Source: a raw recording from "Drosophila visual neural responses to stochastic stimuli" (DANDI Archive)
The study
The authors change ion channel expression in single cell types of the fly's motion-detection circuit and ask how the timing of these inputs affects the speed tuning of motion detection. T4 (light edges) and T5 (dark edges) are direction-selective cells; Tm3 is one of the cells that excite T4.

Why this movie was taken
It is one of many recordings comparing manipulated and control flies, not chosen for what it shows, so it may be uneventful. A living female fly carries RNAi against the potassium channel slowpoke in Tm3. T4 and T5 in the optic lobe express GCaMP6f (brighter when calcium rises), imaged by two-photon at 930 nm. Left panel: fluorescence, fixed contrast. Right panel: dF/F against each pixel's 25th percentile in the clip, from -32.1% (black) to +342.4% (white), with dim pixels damped. The clip covers 0 to 59.69 s (raw frames 1-780 of 12762), four raw frames averaged per frame, about 0.31 s apart, taking the stated 13 Hz as correct (the series header says 3 Hz). Visual stimuli were used in the session, but what was shown and when is not stored. Scale is not recorded. Stripes or uniform flicker are probably stray stimulus light; motion correction can leave black margins and jumps. Bleaching is not corrected.

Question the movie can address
Does fluorescence in the imaged T4 and T5 neurons change during this minute, and if so where and when?

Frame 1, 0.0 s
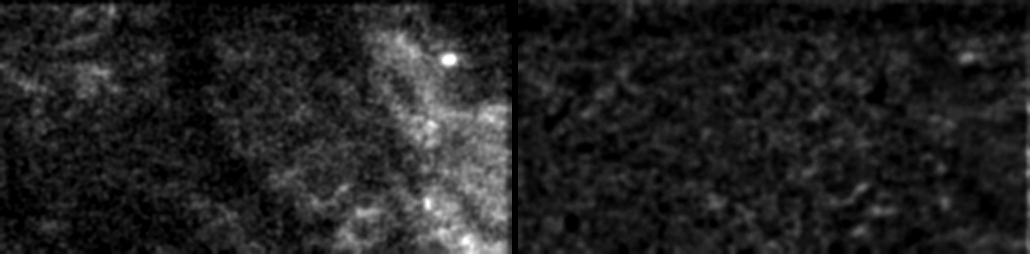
T4 and T5 neurons are the fly's first strongly direction-selective cells, T4 for moving light edges and T5 for dark ones. From other work, T4 dendrites lie in the innermost medulla layer and T5 dendrites in the lobula, where each compares inputs from neighbouring points in space that arrive with different delays. Their axons end in four lobula plate layers, one per preferred direction (PMC5582866). Tm3 helps excite T4 but is not a major T5 input. RNAi here targets Tm3's slowpoke, a calcium-activated potassium channel that normally helps repolarize cells, so the knockdown may alter the timing of T4's drive. GCaMP6f reports the resulting calcium in T4 and T5, not in Tm3.

The neurons start near their resting calcium level: dF/F is low and grainy across the tissue, with only faint flecks along a few short processes. Resting fluorescence is strongest in a dense neuropil region on one side, whose identity this frame cannot settle. A dark gap separates it from weaker labelled tissue. That unevenness reflects neurite density and GCaMP expression as well as calcium. One very bright spot beside the neuropil stands about 135% above its own baseline, the strongest dF/F here, so it may carry raised calcium or lie better in focus than later. No coordinated response is evident yet.

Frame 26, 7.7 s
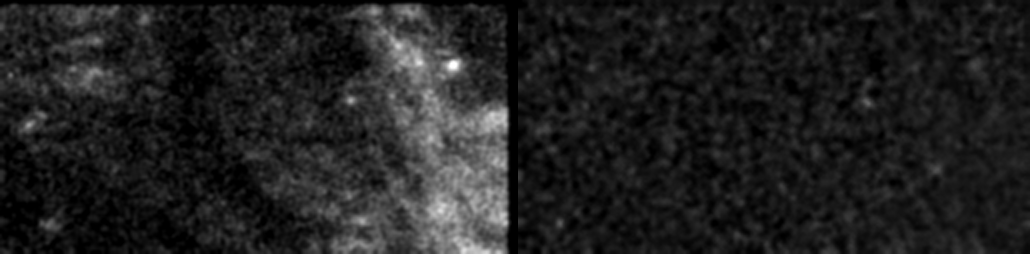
The T4 and T5 population stays near resting calcium, with no response spreading through the dense terminal-rich neuropil or the weaker tissue beside it. dF/F remains low and grainy, and the neuropil's texture only flickers from moment to moment. The flecks along short processes at the start are gone within about 2.5 s. I would now read them cautiously: the tissue shifts slightly and fine structures change together, so a neurite moving through the thin optical plane could explain them as well as a brief calcium rise.

One small spot in the dim tissue bordering the neuropil is visible by 5.2 s and again at 7.7 s, when it gives a faint, local dF/F signal. It could be a single neurite or varicosity with slightly raised calcium, or one drifting into focus. Such quiet would fit cells receiving no effective moving edge, but without stimulus timing it says nothing about how the Tm3 knockdown affects T4.

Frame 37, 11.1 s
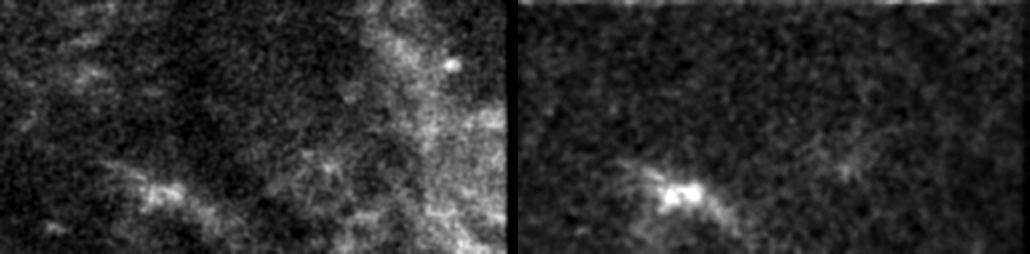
A group of T4 or T5 neurites now shows the clip's first strong calcium rise. It begins at 10.8 s in two places: where dim tissue meets the lower end of the dark gap, on the side away from the dense neuropil, and in tissue beside the neuropil, where dF/F already nears 200%. Both were at baseline at 10.5 s. By 11.1 s the gap-edge signal lies a little farther along the gap, with two swellings near the top of the dF/F scale and tapering processes on either side, while the patch beside the neuropil has shifted the same way and dimmed. Such a rise within about 0.6 s fits GCaMP6f reporting calcium entry during strong depolarization.

The landmarks keep their places and focus as well as in quiet frames, so brain movement is unlikely to explain this. The background brightens evenly across all tissue from about 8.3 s, as stray light from a brightening stimulus would do. Four other flies of this dataset, one of them a genetic control, begin to respond at 10.5 to 11.1 s too, so a shared visual stimulus is far likelier than spontaneous activity. A light edge would favour T4, but T4 and T5 cannot be told apart here.

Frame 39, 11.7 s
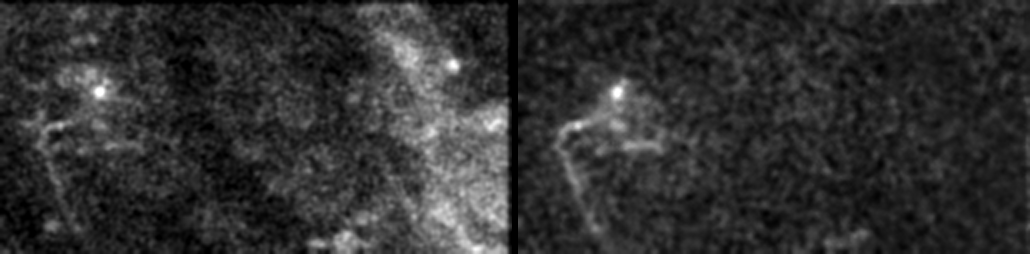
The calcium signal passes from one set of T4 or T5 neurites to its neighbours instead of staying in the cells that rose first. By 11.4 s the two swellings have dimmed and a broader, weaker group is active beside them, farther along the edge of the dark gap. By 11.7 s that group has lost most of its signal, and a bright varicosity, a thin bent process and a short straight one stand out farther on in the same direction. The fainter patch beside the dense neuropil shifts the same way at 11.4 s, then sinks toward noise. The neuropil itself stays quiet.

Because neighbouring columns sample neighbouring points in space, an edge crossing the visual field would recruit cells in this order. Each response is brief: where the first neurites lit, dF/F falls to about half in 0.3 s and to about 5% in 0.6 s. That is quick but possible for GCaMP6f, whose signal decays at roughly 1 to 5 per second at 20 °C (PMC5138832). The landmarks hold their usual places, so tissue moving through focus is not needed to explain the spread.

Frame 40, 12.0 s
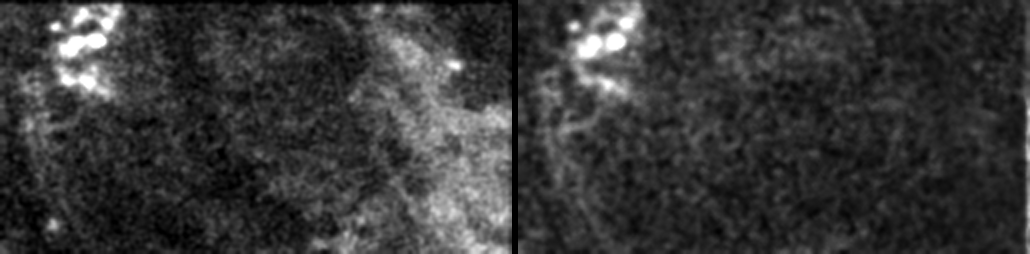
The wave of calcium reaches the next T4/T5 neurites along the same strip. Within 0.3 s a cluster of rounded swellings, probably axonal varicosities, lights up farther along in the same direction, several of them near the top of the dF/F scale. Meanwhile the short straight process vanishes, and the bent process and its long extension fade.

New outlines do not need new anatomy in the plane: GCaMP6f is dim at low calcium, so terminals that were nearly invisible at rest appear when their own cells depolarize. The dense neuropil and the steady spots keep their places and focus to within the small jitter of quiet frames, which argues against the whole brain moving. A very local displacement cannot be excluded, but an edge moving on across the visual field, recruiting one column after another, explains both the order and the steady advance. The background has kept brightening since 10.5 s, again as if a light edge were filling the stimulus.

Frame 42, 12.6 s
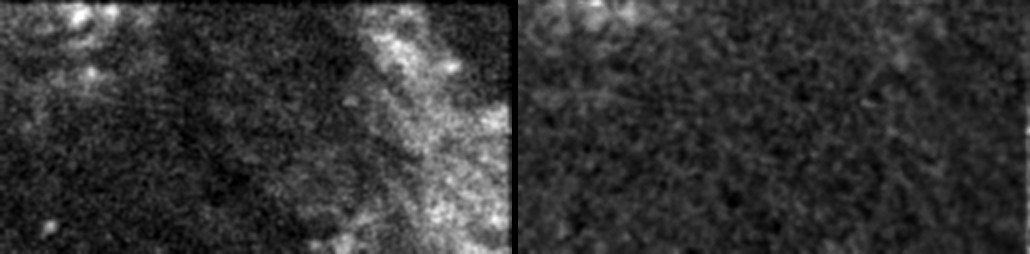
The calcium wave in these T4/T5 processes runs out at the far field edge, so the first episode ends because the active columns lie beyond the view. At 12.3 s the bright profiles merge into a saturated patch there, continuing the same progression, while the lower swellings and bent process disappear. By 12.6 s only weak spots remain, with dF/F slightly raised. The wave has crossed the field in about 1.8 s.

Where the last group lit, the signal drops to about 30% in 0.3 s and to a few per cent in 0.6 s. That fits calcium clearing after a short depolarization and lies at the quick end for GCaMP6f. The vanished processes leave little resting outline because the indicator is dim at rest. The dense neuropil and two bright spots keep their places, so a body movement is not needed. Calling the rounded profiles varicosities remains tentative, since without scale cell bodies are possible. The neuropil shows no matching response.

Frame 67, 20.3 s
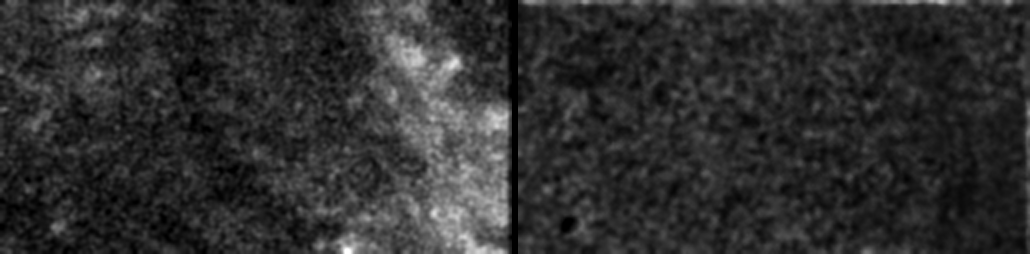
The T4 and T5 strip along the dark gap returns to resting calcium and stays there while the background light remains high. The last raised signal at the field edge is gone by about 13.2 s, and for the next seven seconds dF/F there stays low and grainy. Steady brightness therefore does not drive these cells, as expected of neurons that need motion, and there is no prolonged calcium plateau.

The exception is a compact profile at the dense neuropil's lower border. It flashes to about 270% at 14.5 s, about 260% at 18.8 s and 180% at 20.0 s, each time for one or two frames. It may be spontaneous calcium entry in one varicosity or a profile slipping in and out of the plane at the field edge; the movie cannot separate these. At 20.3 s a compact labelled spot in the dim tissue is fainter and slightly displaced, leaving a small dF/F hole, so some local movement does occur. It comes without any signal along the gap.

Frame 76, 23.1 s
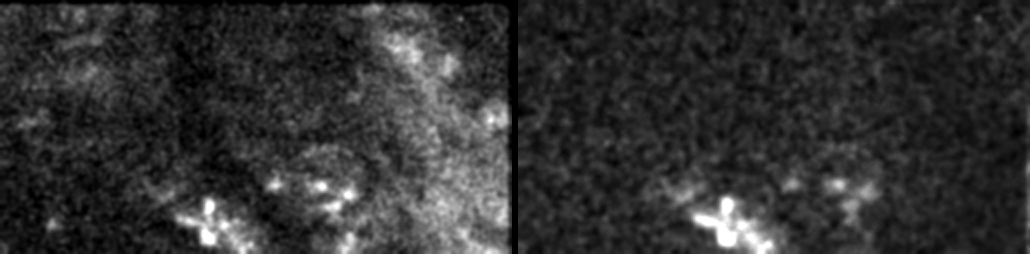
A second burst appears in the T4/T5 processes, about 12 s after the first and in the same two kinds of place. The profile at the dense neuropil's lower border flares again at 20.6 to 21.5 s, with faint processes near the field edge. The burst itself begins beside the neuropil at 22.5 s. By 22.8 s the lower end of the gap edge has joined, and by 23.1 s the gap-edge group is a branched profile saturating dF/F, with a weaker arc of spots near the neuropil.

The compact spot and the dense neuropil hold their places at 23.1 s, so calcium entry is likelier than movement. The outlines overlap those at 10.8 and 11.1 s only in part, so partly different cells or branches are active. The other flies respond again at 22.8 to 23.7 s, which points to the stimulus. The stray light had begun to dip by about 21.8 s, so a dark edge recruiting T5 is possible. The dense neuropil shows no matching rise.

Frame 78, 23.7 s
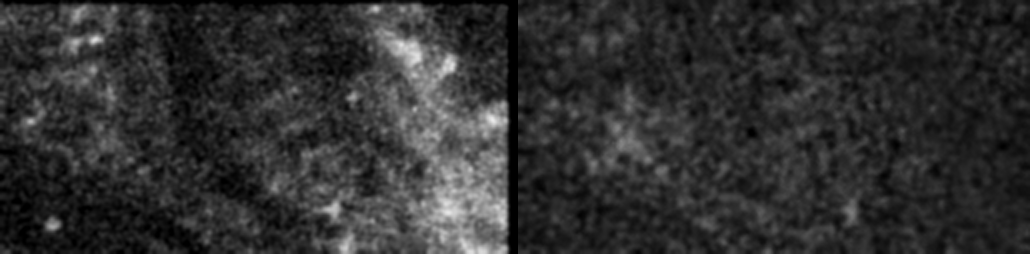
The second wave moves on from the first bright branches, so their collapse marks the passing of the active site along the T4/T5 strip. Where dF/F saturated at 23.1 s it falls to about 25% of its value in 0.3 s and 6% in 0.6 s, quick but within what GCaMP6f can follow. By 23.4 s a faint band lies farther along the gap edge, and by 23.7 s a weak, diffuse rise lies farther still, in the same direction as the first episode.

The spots beside the dense neuropil fade too, leaving faint curved strands and then one small profile slightly above baseline. The compact spot in the dim tissue keeps the same brightness and place throughout, which gives no sign of the brain settling back. The weakness of the signal at this stage may mean that few active cells cross the plane here. The neuropil again shows no matching response.

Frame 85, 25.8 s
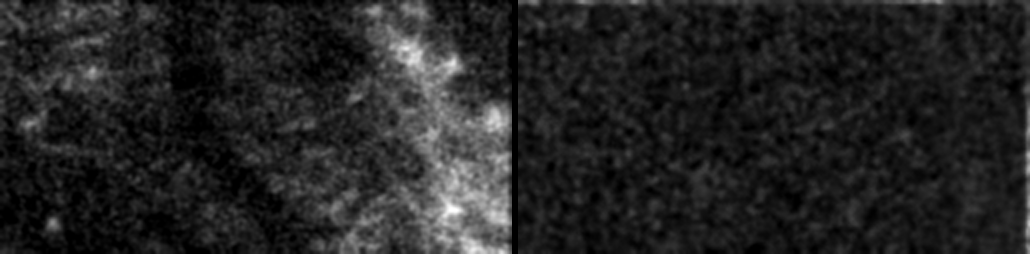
The second wave reaches the far part of the T4/T5 strip and runs out at the field edge, the same route and order as the first. At 24.0 s one compact profile saturates dF/F, with weaker processes around it. By 24.3 s it is a little dimmer but in place, while neighbours toward the field edge brighten. By 24.6 s strong signal remains only at that edge, and by 25.2 s it has nearly gone.

That compact profile shows calcium entry well: a faint resting spot occupies the same place before and after, the signal stays above 250% for two frames, and it then lingers near 60% for about a second. The compact spot in the dim tissue shifts only slightly at 24.6 s.

The stray light falls steadily from about 24 s to its low level at 25.8 s, so the stimulus is darkening, and a dark edge driving T5 is likely. In other work T4 and T5 cells that share a preferred direction end in the same lobula plate layer (PMC7069908), which fits the reuse of this strip. The dense neuropil stays quiet.

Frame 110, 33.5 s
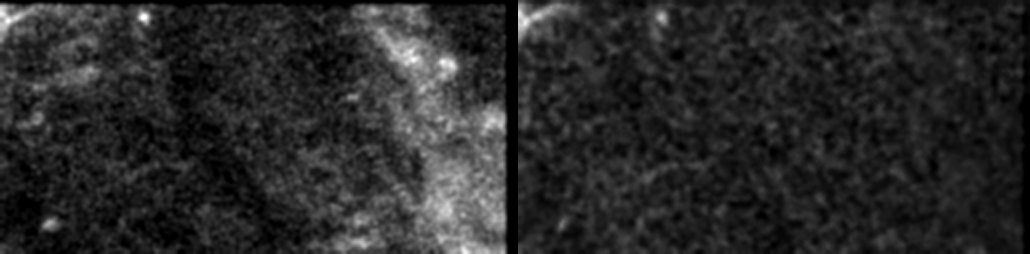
The T4 and T5 population stays near resting calcium for about six seconds while the stimulus light is low, then a few processes brighten in what may be the start of a third episode. A short thin neurite in the dim tissue beyond the dark gap shows slight dF/F at 32.3 s, strengthens at 32.9 s and is indistinct by 33.5 s. By then a curved process at the field edge and a compact profile nearer the gap stand out, with moderate to strong dF/F.

This onset comes about 11 s after the second, and the even background brightens again from about 32.5 s, as it did before the first. A light edge is therefore probably entering the fly's view. The new signal begins at the field edge where the earlier waves ended. The steady spots shift only slightly, together with the whole field, as they also do at 28.0 s without any burst, so sideways movement does not create these signals. The dense neuropil shows no matching response.

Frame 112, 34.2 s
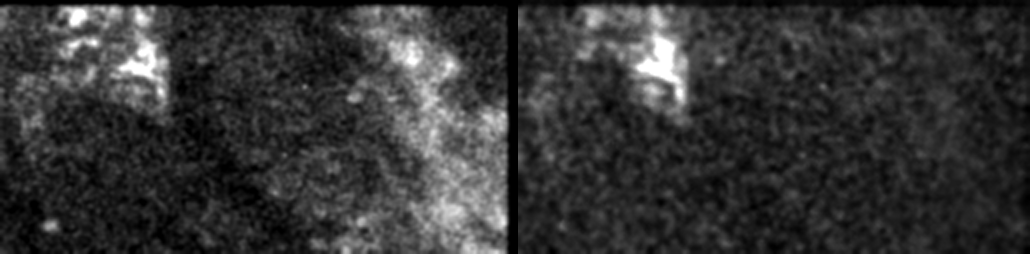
The third episode becomes a full wave in the T4/T5 processes along the gap edge. The compact profile seen at 33.5 s saturates dF/F by 33.8 s and gains a tapering extension with a weak haze beside it. By 34.2 s a branched profile lies deeper into the field, with a thin process along the gap and smaller profiles in the dim tissue on the far side from it. The curved process at the field edge has meanwhile faded.

This wave starts where the earlier two ended and advances the opposite way, and its bright strip lies closer to the gap, beside the strip they used. Adjacent lobula plate layers prefer opposite directions in other work (PMC7069908), so an edge moving the opposite way probably now drives a neighbouring layer. The light is still rising, as for a light edge and T4. The steady spots and neuropil hold their places, so depth movement is not needed: new branches can appear because their cells have just depolarized. No partner signal beside the dense neuropil is evident yet.

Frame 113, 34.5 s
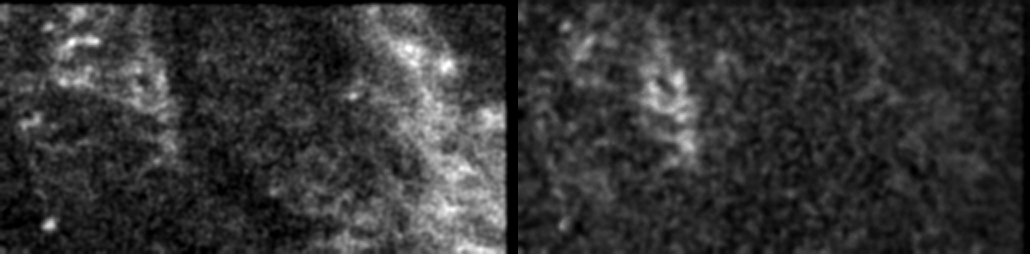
The wave moves on along the gap edge, and a mesh of T4/T5 neurites replaces the brightest branches within 0.3 s. Where the branched profile saturated dF/F, the signal has dropped to about 40%, and moderate, curved strands now surround a dark centre, with more patches reaching farther along the gap. As calcium clears in the first cells, their neighbours become the brighter ones, so the outline changes even if the plane does not. The dark centre could be space between neurites or, less surely, an unlabelled nucleus in a cell body.

The steady spot in the dim tissue and the dense neuropil vary no more than in quiet frames, so these frames give no clear sign of a depth shift, although a small local one cannot be excluded. A bent process on the far side from the gap still shows in fluorescence but gives only weak dF/F. The wave is advancing away from the field edge where it began, opposite to the first two. That fits an edge moving the other way across the same part of the visual field.

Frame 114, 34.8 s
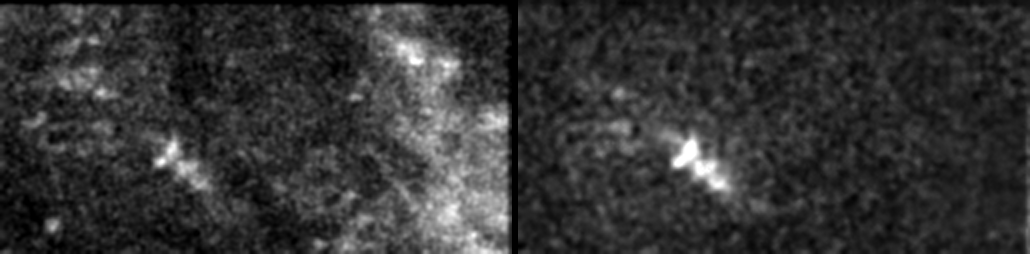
The calcium wave recruits the next T4/T5 neurites along the gap edge. The mesh of strands is almost gone, while a two-lobed profile at its lower end saturates dF/F and leads into a chain of two or three smaller swellings farther along the gap. The chain had little outline at 34.5 s, as expected of terminals whose GCaMP6f is dim until calcium enters.

Across the dim tissue the bent process fades to a trace. The steady spot and the dense neuropil stay within their usual range of brightness and position, so the change of outline does not by itself show a change of depth. The two-lobed profile overlaps tissue that was already moderately bright, which suits calcium rising in place.

The beaded chain could be varicosities on one neurite or several neighbouring processes. The wave keeps advancing away from the field edge where it began, at a steady pace, as successive retinotopic recruitment by one moving edge would produce.

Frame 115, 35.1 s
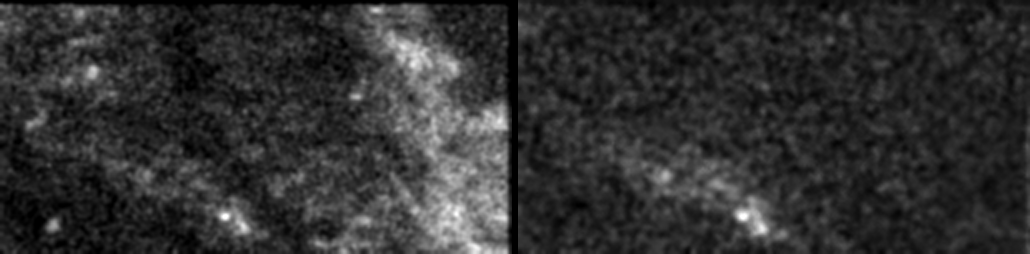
The front of the third wave moves on along the gap edge, and the T4/T5 processes it leaves behind lose most of their signal. The saturated two-lobed profile and beaded chain have dropped to about a quarter of their dF/F by 35.1 s. Farther on, where only a faint patch showed at 34.8 s, a compact swelling and a short curved process beside it now give strong dF/F. Behind them lies a weak, patchy band.

That band overlaps the strip active 0.3 s earlier, so calcium still clearing there probably contributes, along with neighbouring neurites. The sites lit at 34.5 s are already back near baseline. The steady spots stay in focus with almost no dF/F, so the tissue has not moved noticeably. Neighbouring columns recruited in turn by an edge now explain the whole sweep, which has taken about 1.6 s, nearly the pace of the first but in reverse. The dense neuropil again shows no matching response.

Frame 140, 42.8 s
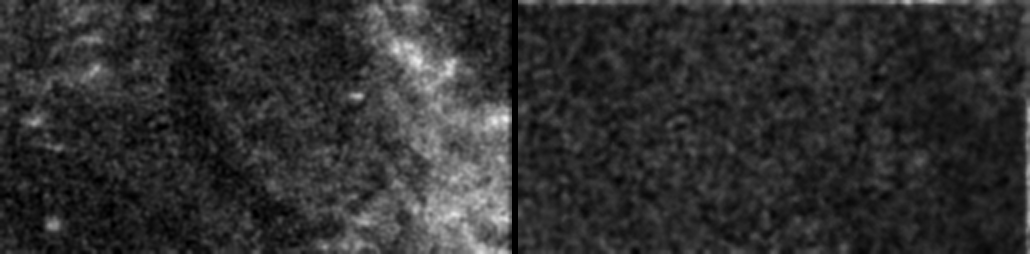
The third wave ends beside the dense neuropil, and the T4/T5 processes then stay near resting calcium through 42.8 s. The last gap-edge signal weakens at 35.4 s and is gone by 35.7 s. Meanwhile a small group beside the neuropil's lower part brightens to about 130 to 150% at 35.7 s and fades by 36.6 s. This partner lit first in the first two waves and lights last in this one, so its place in the order reverses with the direction, as a retinotopic map would predict.

The background light stays high for the rest of the interval without further gap-edge activity. Steady brightness again fails to drive these cells. At 36.3 s several landmarks fade, including the spot beside the neuropil, so the focus can change slightly, but no gap-edge signal appears; such movement does not by itself produce a wave. A profile at the neuropil's lower border brightens modestly at 40.3 s, from focus or a small calcium rise.

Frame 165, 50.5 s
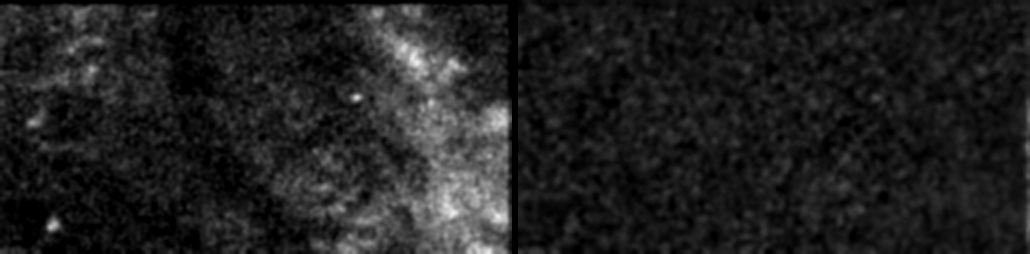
The T4/T5 processes carry a fourth, weaker wave that runs the same way as the third. It appears at the field edge at 45.8 s, about 12 s after the third began, and moves along the strip nearest the gap: two bright swellings at 46.5 s, then at 46.8 s a thin straight neurite, a curved gap-edge group and a patch on the gap's opposite edge. By 47.4 s the signal has reached the tissue beside the neuropil's lower part, and the gap edge is nearly quiet by 47.7 s. The steady spots stay in place and in focus, so calcium entry fits well. The other flies respond at 45.5 to 46.8 s too.

The group beside the neuropil keeps weak to moderate dF/F, with a branched or Y-shaped outline, until about 49.8 s. That outlasts a single brief rise, so its cells were probably driven again or for longer. The dense neuropil shows no broad response.

The even background falls from 47.7 s almost to its dark level by 50.5 s. This is stimulus light switching down, neither bleaching nor falling calcium, and it suggests a dark edge acting on T5.

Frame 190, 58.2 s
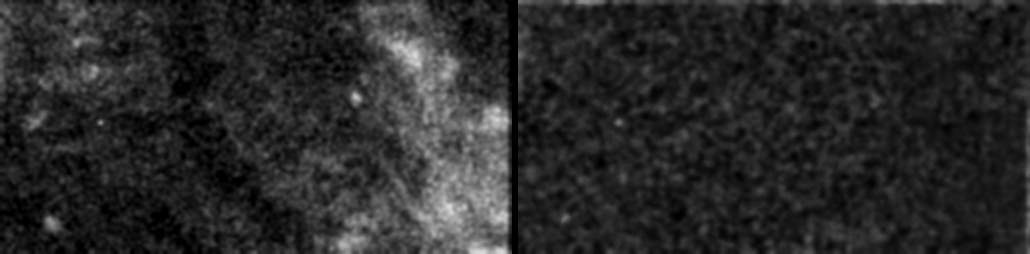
The T4 and T5 neurons stay near resting calcium through 58.2 s while the stimulus light is low, with no signal along the gap edge and no broad rise in the dense neuropil. Only a weak trace of the group beside the neuropil's lower part is left, at 51.1 s. The earlier 11 to 13 s spacing would put a fifth episode at about 57 to 59 s, so this quiet does not yet break the rhythm.

The plane still seems to shift a little in depth: the spot beside the neuropil dims at 54.2 s, when a small ring-like profile appears in the neuropil with almost no dF/F, and the compact spot in the dim tissue dims and moves slightly at 58.2 s. Neither change brings a wave, so modest movement alone is not enough to make these cells seem active.

Background dF/F rises evenly from about 56.3 s, most visibly in weakly labelled tissue where the same added light weighs more. It began this way before the first and third waves, so the stimulus is probably brightening again.

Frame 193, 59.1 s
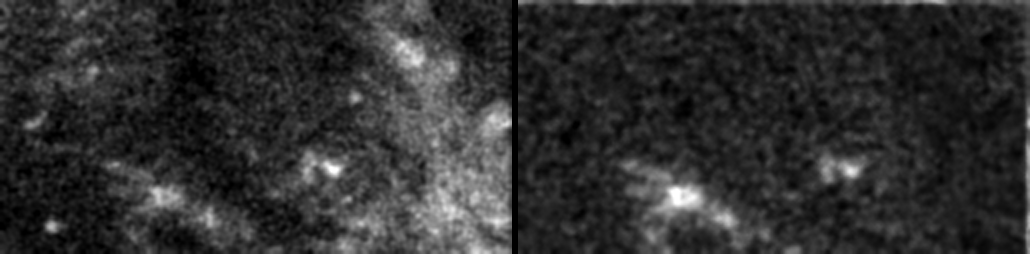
A fifth episode recruits T4/T5 processes on both sides of the dark gap, about 12 to 13 s after the fourth began, so the rough rhythm holds. A faint signal where the gap edge meets the lower field edge at 58.5 s becomes weak groups at 58.8 s, both there and beside the neuropil's lower part. By 59.1 s the gap-edge group is branched, with a saturated centre, and a two-lobed partner glows across the gap; both lie farther from that field edge than 0.3 s before.

This repeats the first wave: the gap-edge group has nearly the outline and place it had at 11.1 s, exactly 48 s earlier, while the stimulus light rises again. Brain movement would hardly reproduce the same branches at the same step, so the same neurons are probably responding to the same edge. The other flies also respond from 57.5 to 59.4 s. Both steady spots hold their places. Because the light is rising, T4 is the likelier source, but T5 cannot be excluded. The dense neuropil still shows no broad rise, and nothing here isolates the Tm3 knockdown.

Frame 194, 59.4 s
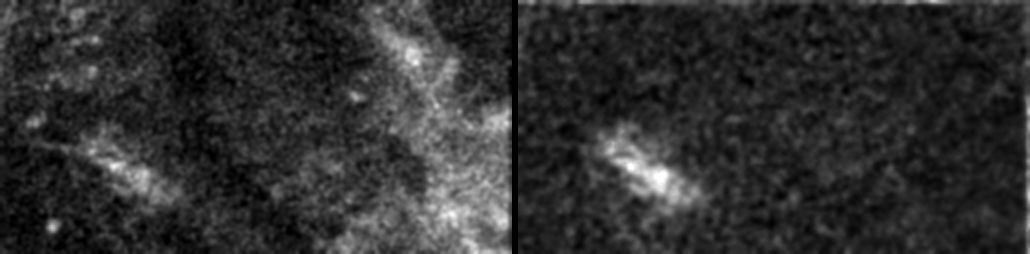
The fifth wave moves on along the gap edge, where T4/T5 processes farther from the lower field edge now carry the strong signal. One weakly raised profile at 59.1 s brightens close to its own place, as calcium entry would produce, and the former saturated centre keeps moderate dF/F as its calcium clears. The trailing processes nearest that field edge drop out. The broad group matches the one at 11.4 s closely in place and outline.

The partner across the gap falls to about a fifth of its dF/F within 0.3 s, at the quick end for GCaMP6f; the same place also dimmed at this step of the first wave. Its edge may slip slightly out of the plane, but the steady spots hold.

Over this minute, brief waves recur every 11 to 13 s, each timed to a rise or fall of the stimulus light, without a broad response in the dense neuropil. They are best read as T4/T5 cells recruited in turn by moving edges, with local movement adding little.

